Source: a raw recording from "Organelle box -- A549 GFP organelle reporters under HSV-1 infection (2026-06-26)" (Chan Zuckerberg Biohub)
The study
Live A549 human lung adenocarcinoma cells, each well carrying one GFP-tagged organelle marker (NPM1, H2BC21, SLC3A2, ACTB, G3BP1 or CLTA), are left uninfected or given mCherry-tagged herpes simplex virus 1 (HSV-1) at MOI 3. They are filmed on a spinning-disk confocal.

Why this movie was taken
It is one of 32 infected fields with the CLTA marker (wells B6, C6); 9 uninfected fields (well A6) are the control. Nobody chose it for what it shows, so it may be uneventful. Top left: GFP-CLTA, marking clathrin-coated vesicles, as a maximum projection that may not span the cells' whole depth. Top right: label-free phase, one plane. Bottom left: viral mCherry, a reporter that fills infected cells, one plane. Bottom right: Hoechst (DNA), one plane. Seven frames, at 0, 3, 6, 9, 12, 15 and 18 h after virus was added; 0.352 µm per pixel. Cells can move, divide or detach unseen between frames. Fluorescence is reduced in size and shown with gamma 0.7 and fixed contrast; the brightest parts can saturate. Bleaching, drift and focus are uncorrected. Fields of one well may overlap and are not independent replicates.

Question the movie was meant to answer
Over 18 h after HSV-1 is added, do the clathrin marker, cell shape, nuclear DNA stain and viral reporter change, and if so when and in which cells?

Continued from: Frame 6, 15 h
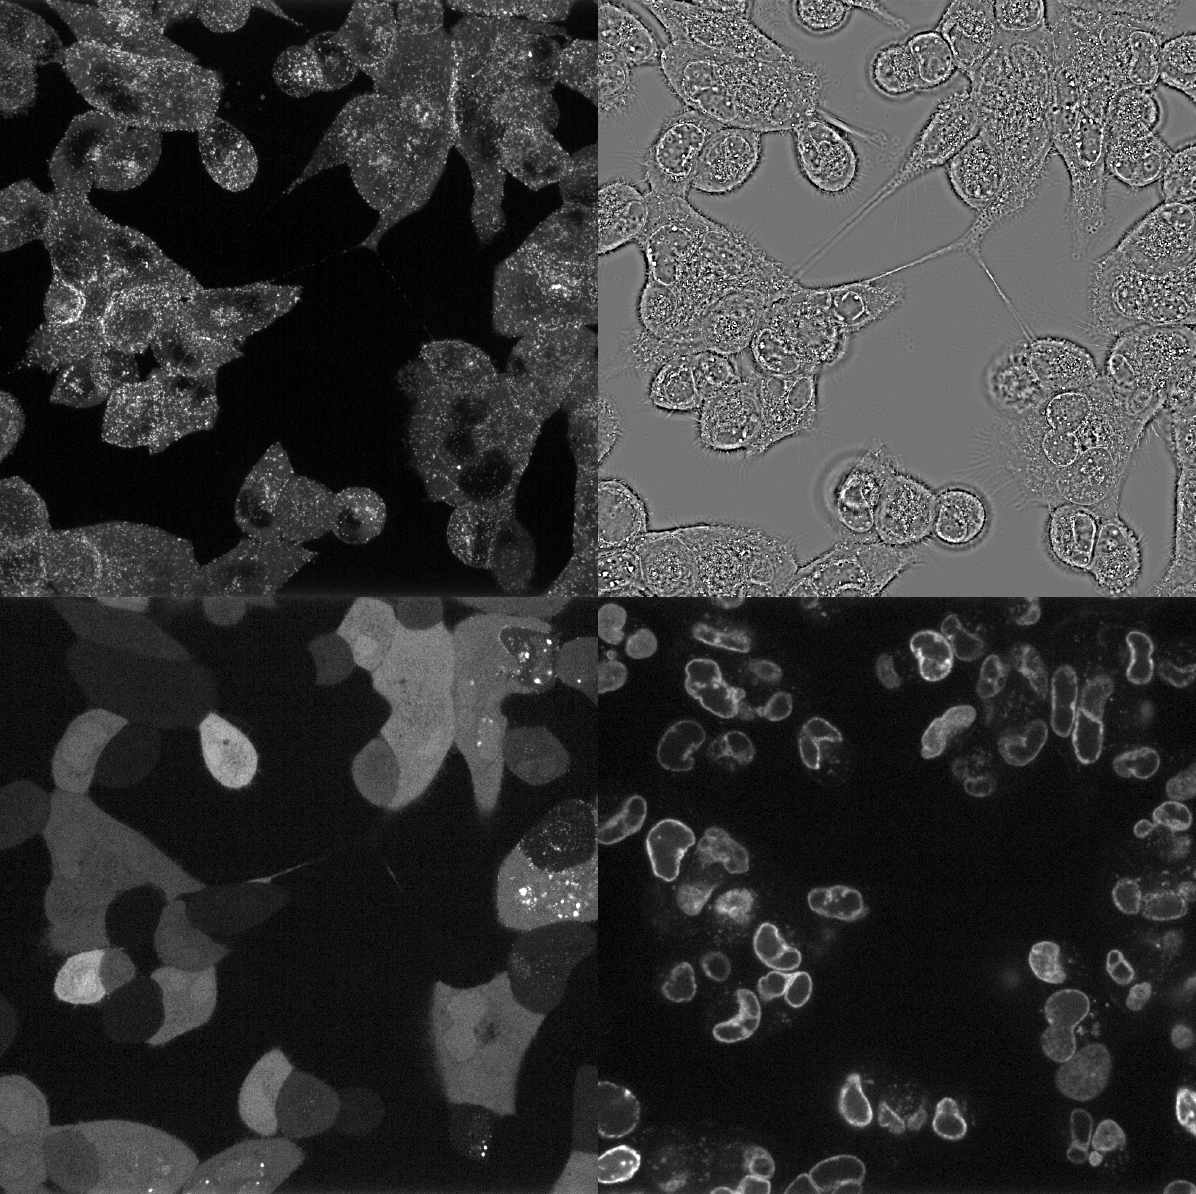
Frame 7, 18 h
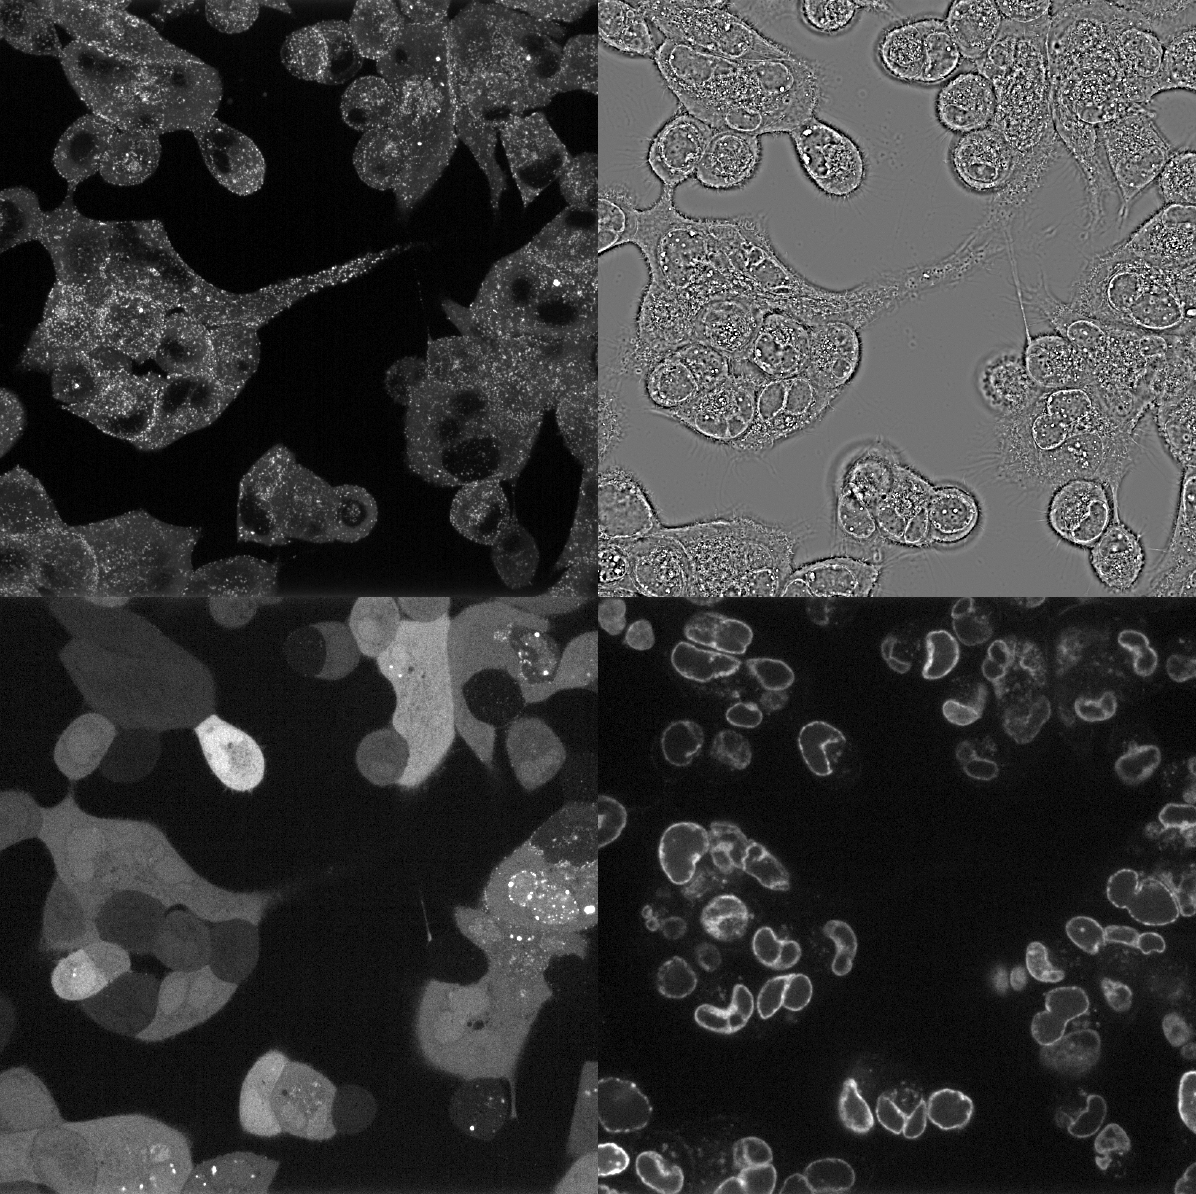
Infected cells are moving deeper into replication, with both reporter and nuclei still changing. The broad positive cell keeps its hollow two-lobed nucleus, while the companion nucleus that stayed filled until 15 h is now dimmer and blurred at one side, perhaps starting to remodel or leaving focus. In the lower trio, the middle cell went from dim to bright mCherry while its nuclear profiles became partitioned and rim-stained; its dim neighbour also has an enlarged, hollow nucleus, so reporter level remains a poor guide to chromatin stage.

The dim, punctate neighbour wedged against the broad cell has also changed: its reporter has risen about threefold to match the broad cell, and the sharp mCherry border between them is gone. Local cell–cell fusion would do this, though overlap or a coincident rise in expression is not excluded.

Coarse mCherry puncta now cluster around paired hollow nuclei in one right-hand cell. This perinuclear position suits lysosomes or reporter aggregates better than scattered debris.

Shape change is not only retraction: the left cluster's tapered cell has rounded in, but the large positive cell now extends a broad process carrying GFP-CLTA puncta toward the upper cells, and total cover has almost stopped falling. Puncta persist generally, while juxtanuclear clusters look less distinct and nuclear voids larger, perhaps because swelling nuclei displace the cytoplasm. Coat loss is not shown.

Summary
HSV-1 expresses its genes and replicates its DNA in the nucleus, while clathrin coats sort membrane cargo at the cell surface, Golgi and endosomes. At 0 h the A549 sheet was spread and nearly confluent, with GFP-CLTA puncta, juxtanuclear clusters and no reporter. By 3 h cells were retracting. Faint mCherry appeared in a few cells at 6 h, reached about a dozen by 9 h and most by 15 h, with large differences between neighbours.

Chromatin remodelling followed in the same window: rim-stained nuclei were rare at 6 h, typical of brighter cells at 9 h, and widespread, often partitioned and in some cells enlarged, by 15–18 h. Viral replication compartments pushing host chromatin outward probably explain this (PMC6832731), though none was labelled. Meanwhile the sheet broke into clusters of rounded cells linked by tethers, its cover falling from about 97% to 57%, and one large infected cell extended a broad process between 15 and 18 h. Clathrin puncta persisted throughout; juxtanuclear clusters became less distinct.

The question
Largely answered for reporter, nuclei and shape. The reporter rises from 6 h, asynchronously, into most cells by 15 h. Nuclear DNA stain shifts to the rim from 6–9 h, first mainly in reporter-positive cells, then also in dim ones; three uninfected fields show almost no such nuclei and no mCherry. Cell shape changes from 3 h, before the reporter. Two other infected fields, one from a second well, retract in the same way, whereas the uninfected fields, which start sparser, fill in to near confluence and contain dividing cells. Retraction therefore goes with virus exposure, and its reporter-negative cells are probably late expressers, but a direct effect of the inoculum is not excluded. GFP-CLTA puncta survive even in bright cells. Juxtanuclear clusters weaken by roughly 40% here and 25–30% in the other infected fields, but also by about 15–25% in uninfected ones, so any infection effect on clathrin is modest and rounding, nuclear swelling and bleaching could contribute.

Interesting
1. Reporter level and chromatin stage come apart: some dim cells have hollow nuclei, and from 9 to 15 h the broad positive cell holds a hollow two-lobed nucleus beside a filled one. Nuclei sharing a cytoplasm may start replication independently. Confidence is high for the mismatch between cells and moderate within one cell, since the pairing persists over three frames but membranes are unlabelled. Test with membrane labelling, z-stacks and ICP8 staining.

2. Coarse mCherry puncta appear by 9 h and ring paired hollow nuclei in one cell at 18 h. They are absent at 0–6 h and from uninfected fields, so they are not ordinary autofluorescence. At 12–15 h they lie on slightly raised GFP on average, though the brightest do not. Reporter in lysosomes, aggregates or engulfed material could explain them. The puncta are certain, their identity is not. Test with LAMP1 labelling, lysosomal inhibitors and untagged virus.

3. Most tightly packed infected cells keep sharp differences in mCherry at 18 h, so clustering occurs without widespread fusion. One exception is a dim cell beside the broad cell, which reaches the same mCherry level and loses its visible border between 15 and 18 h. Confidence is moderate for no general fusion and low for this one fusion. Test by mixing cells carrying two cytosolic dyes and imaging more often.

